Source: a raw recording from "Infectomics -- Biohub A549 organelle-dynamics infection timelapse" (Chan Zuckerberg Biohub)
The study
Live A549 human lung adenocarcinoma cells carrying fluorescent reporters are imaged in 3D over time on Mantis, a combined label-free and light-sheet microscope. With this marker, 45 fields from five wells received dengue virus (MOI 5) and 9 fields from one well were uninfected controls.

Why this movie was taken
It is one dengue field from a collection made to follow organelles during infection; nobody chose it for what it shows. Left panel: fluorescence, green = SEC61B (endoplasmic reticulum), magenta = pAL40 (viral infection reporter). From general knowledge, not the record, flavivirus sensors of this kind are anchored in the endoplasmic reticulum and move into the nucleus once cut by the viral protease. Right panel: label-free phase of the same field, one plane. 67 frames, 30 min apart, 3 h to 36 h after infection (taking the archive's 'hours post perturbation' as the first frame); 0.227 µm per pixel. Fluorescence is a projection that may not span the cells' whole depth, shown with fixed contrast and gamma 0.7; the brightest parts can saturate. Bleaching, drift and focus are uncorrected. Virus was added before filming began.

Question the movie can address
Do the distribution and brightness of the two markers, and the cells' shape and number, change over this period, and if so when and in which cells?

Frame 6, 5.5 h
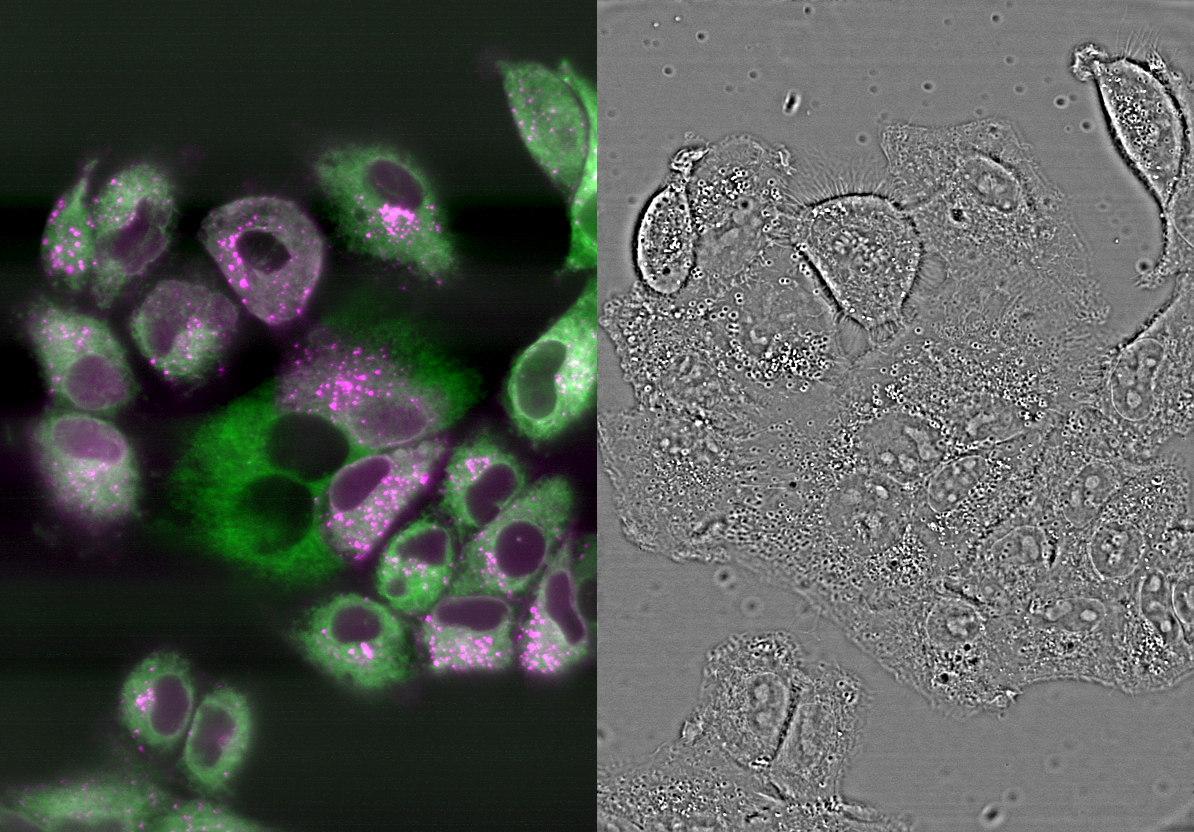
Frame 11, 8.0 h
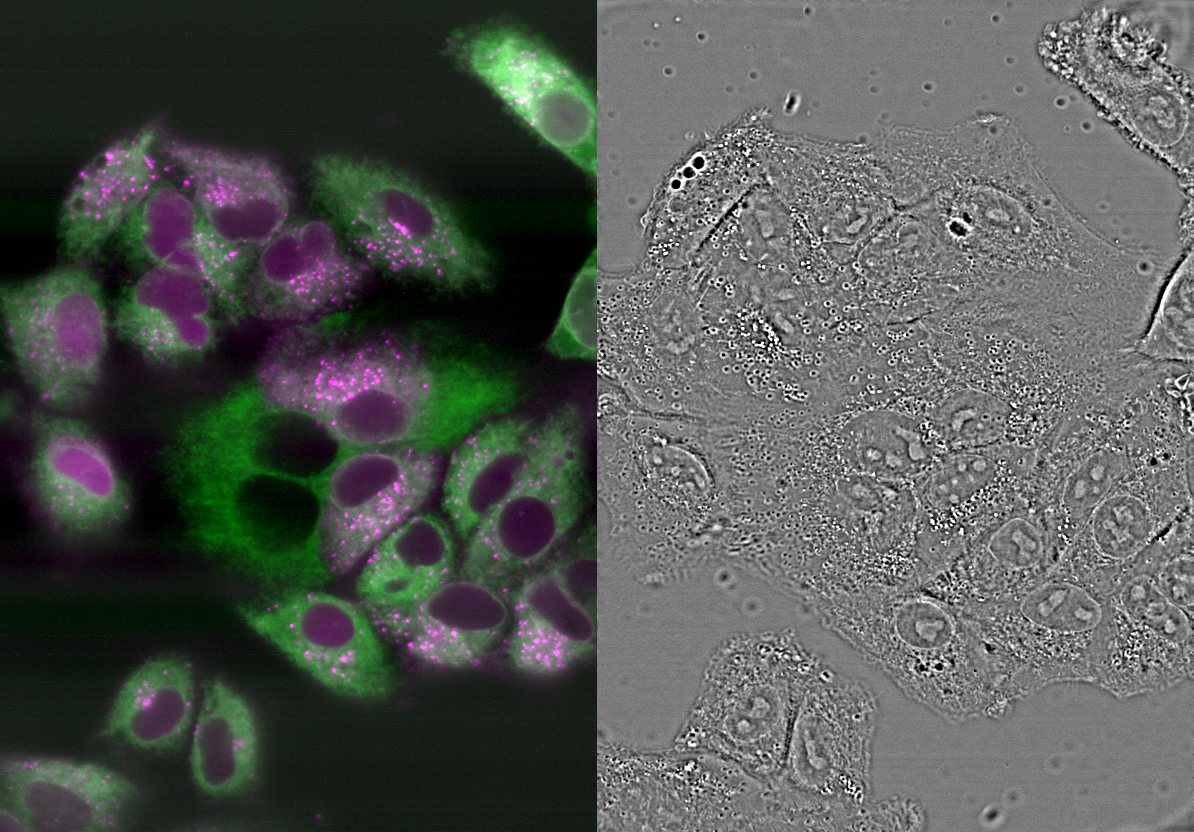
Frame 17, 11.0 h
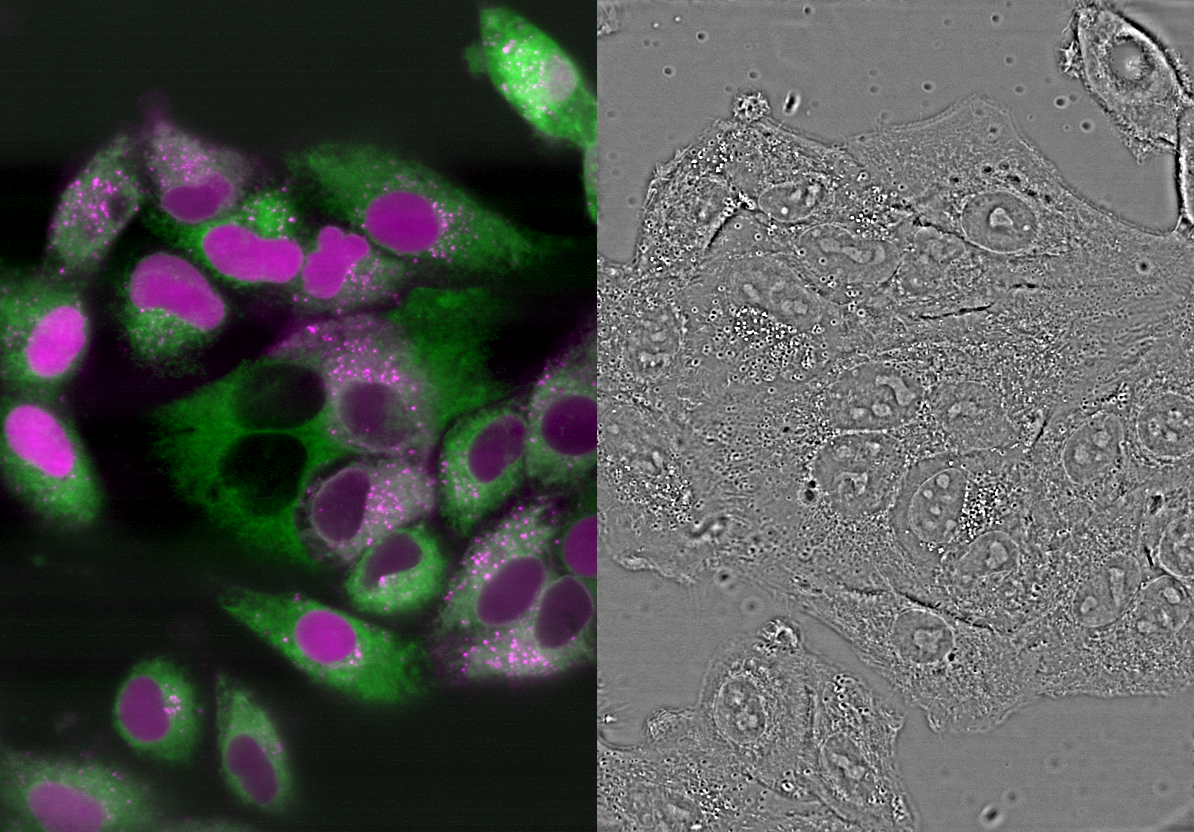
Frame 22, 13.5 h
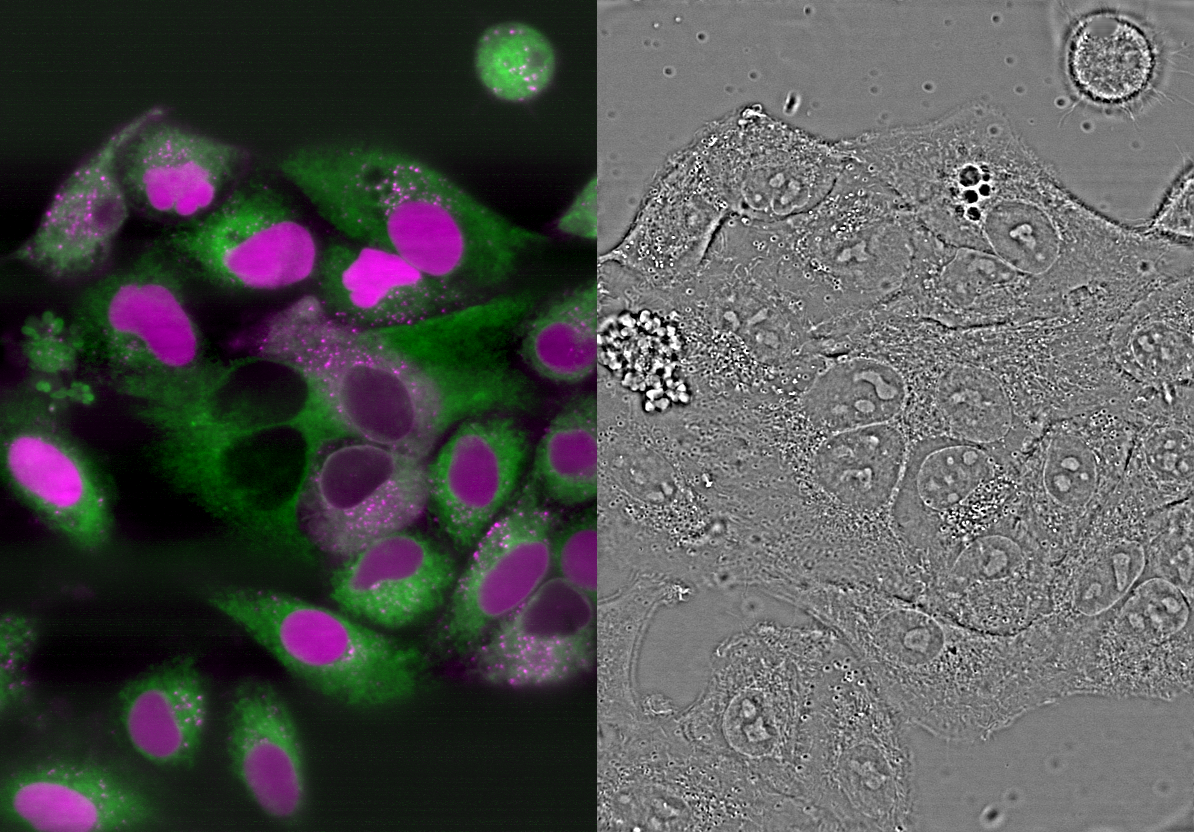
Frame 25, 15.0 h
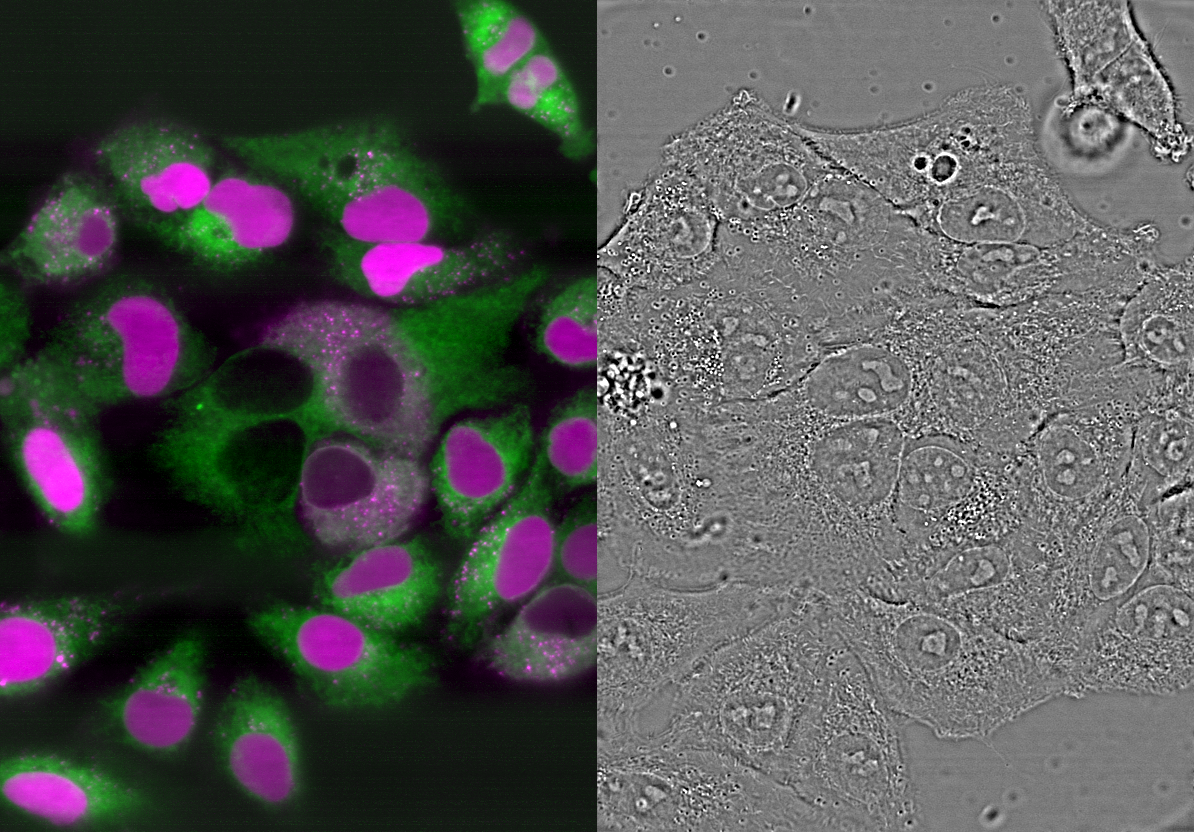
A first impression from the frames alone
In both early sister pairs, the sister that activates later dies first. Frames: in the first pair the upper daughter activates up to about an hour later but dies at 13.5 h, while its sister lasts until about 34 h. I can also follow the pAL40-rich cell's daughters: the lower fills its nucleus by about 10.5 h, the upper only by about 12-13 h, yet the upper blebs at 25.5 h and the lower at 28-28.5 h. The notes did not link these two deaths to one mother. Inference: time of protease onset does not set time of death. The second pair's close death times may reflect shared inherited content, while the first pair's gap argues against a fixed clock. Two pairs could agree by chance.

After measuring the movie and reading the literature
Earlier virus signal does not mean earlier death
In the two dengue-infected sister pairs checked in this film, the sister whose infection sensor switched on slightly later died or collapsed first, but across five such pairs in three wells this held clearly in only three, with one tie and one reversal, so there is no rule.

The decisive test, whether the order repeats in other sister pairs, came out mixed: later activator dies first in 3 of 5 pairs, one tie, one reversal. There is no rule here, and five pairs cannot exclude a weak trend.

The first reader's description of the two named pairs is correct. Both divisions are visible and the identities hold through the crowded cluster. In pair 2 the lower sister fills its nucleus 1.2-1.5 h ahead at every threshold; the upper blebs at 25.5 h and the lower at 28-28.5 h. In pair 1 the lower leads by 1.7 h at 40% of scale but by only 0.4-0.6 h at 50-70%, and its first values are inflated by blur. The upper is in fragments at 13.5 h. The lower stays spread to about 34 h, then contracts and loses nuclear signal without blebbing; death is likely but the film ends first.

I opened four other dengue fields, one per well. In A4, pair C agrees: the slower sister collapses at 35 h. Pair B in the same field is tied to within measurement error. In B4, pair F goes the other way: the upper sister leads by 0.4-1.0 h, blebs at 24 h, and its sister lives on to divide at about 34 h. A3 and B2 gave no usable pair. One uninfected control shows mitoses but neither nuclear filling nor blebbing in 51 of 67 frames.

What is seen is disagreement between onset order and death order in single pairs. Why a cell dies when it does is untested: virus load, cell-death pathway and light damage were not measured. Comparison of sisters within one frame removes bleaching and drift, but the projection makes lags under about half an hour unsafe.

The suggestion that pair 2 died close together by inheritance is weak: 35% of unrelated death pairs in this field fall within 2.5 h. Two mothers that divided with reporter already in the nucleus had daughters dying within 0.5-1.5 h of each other, but these were noticed afterwards and short follow-up favours close pairs.

No paper comes with the record. The nearest opened is FlavER (PMC9640912), with single-cell dengue onset times but no lineage or death timing in the passages read; correlated but imperfect sister death times are known after cisplatin (PMC6299096). This is a correctly seen, ordinary case of variable death timing.

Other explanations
1. Real reversed order (slower onset, faster death), about 0.07. For: 3 of 5 pairs. Against: F reversed, B tied, chance would do this.
2. Earlier onset brings earlier death, about 0.05. For: F. Against: P1, P2, C. Needs tens of pairs.
3. Death time shared through the mother: untested. For: 2 pairs whose mother was already reporter-positive at mitosis died close together, A4 pair E (26.0 and 26.5-27 h) and B2 pair K (28.5 and 29.5-30 h). Against: P1 differs by >20 h, F by >12 h; two further positive-mother pairs had one death just before film end and one sister alive (J, C daughters), so are uninformative. Pair 2's 2.5-3 h gap is not notable: 12 of 34 unrelated death pairs in the main movie (35%) fall within 2.5 h, and 15% within 1.5 h, by-eye times.
4. Tracking error at 8-13 h: rejected.
5. Pair 1's 13.5 h death is unusually early and may be post-mitotic or light damage rather than viral: open. If it is dropped the tally is 2 v 1.
6. Imaging artefact: sisters are compared within the same frame, so bleaching and drift cannot invert order. The projection may miss depth and adds cytoplasm over the nucleus, which makes lags under about 0.5 h (B, late P1, the low thresholds of F) unsafe. Saturation hides final level in P2 and B. Excerpting is not a cause: the full 67-frame file was used.

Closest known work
PMC9640912 (passages read) is nearest: FlavER, an ER-anchored protease-released nuclear reporter in DENV-infected U2OS cells; translocation from about 8 h, half-maximum time per cell (n=23), 20 h of filming. Same kind of sensor and timing; no lineage, division or death timing in the passages read.
PMC6299096 (passages read): sister apoptosis times after cisplatin correlate, imperfectly (rho about 0.64, 93 pairs). Same question, drug instead of virus.
PMC8100109 (passages read): single-cell poliovirus-GFP midpoint and lysis times treated as separate variable parameters, their relations in Fig. S1 (not seen). No sisters.
Search abstracts only: PMC6303304, PMC6039982 (sister or pedigree correlations under drug or toxin, the latter in A549), PMC5850402 (Zika live reporter). PMC7039541 (flavivirus protease reporter) was not available.
Left as new: only that onset order and death order can disagree within dengue-infected sister pairs, in a handful of cases.

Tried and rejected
Automatic tracking swapped identities in pairs A, F, G and H and failed on M; only B, C and D tracks were used for timing, with sampled crops checked by eye, and F was re-measured by hand. C2 has no measured value at frames 11-14. D (A4): lag 0.2-1.8 h, no death seen. J (B4) and the C-cell daughters (main): mother already positive at mitosis, excluded from the order test; one sister of each died at 35.5-36 h, the other was alive at film end. The search for pairs used every second frame in the four dengue movies, so pairs were probably missed and the five are not a census. Controls: one field only; its 16 unviewed frames and the other three control movies were not checked. The same threshold for reporter-filled nuclei found 0-1 object per sampled control frame against 14-19 in the main movie from 17.5 h.

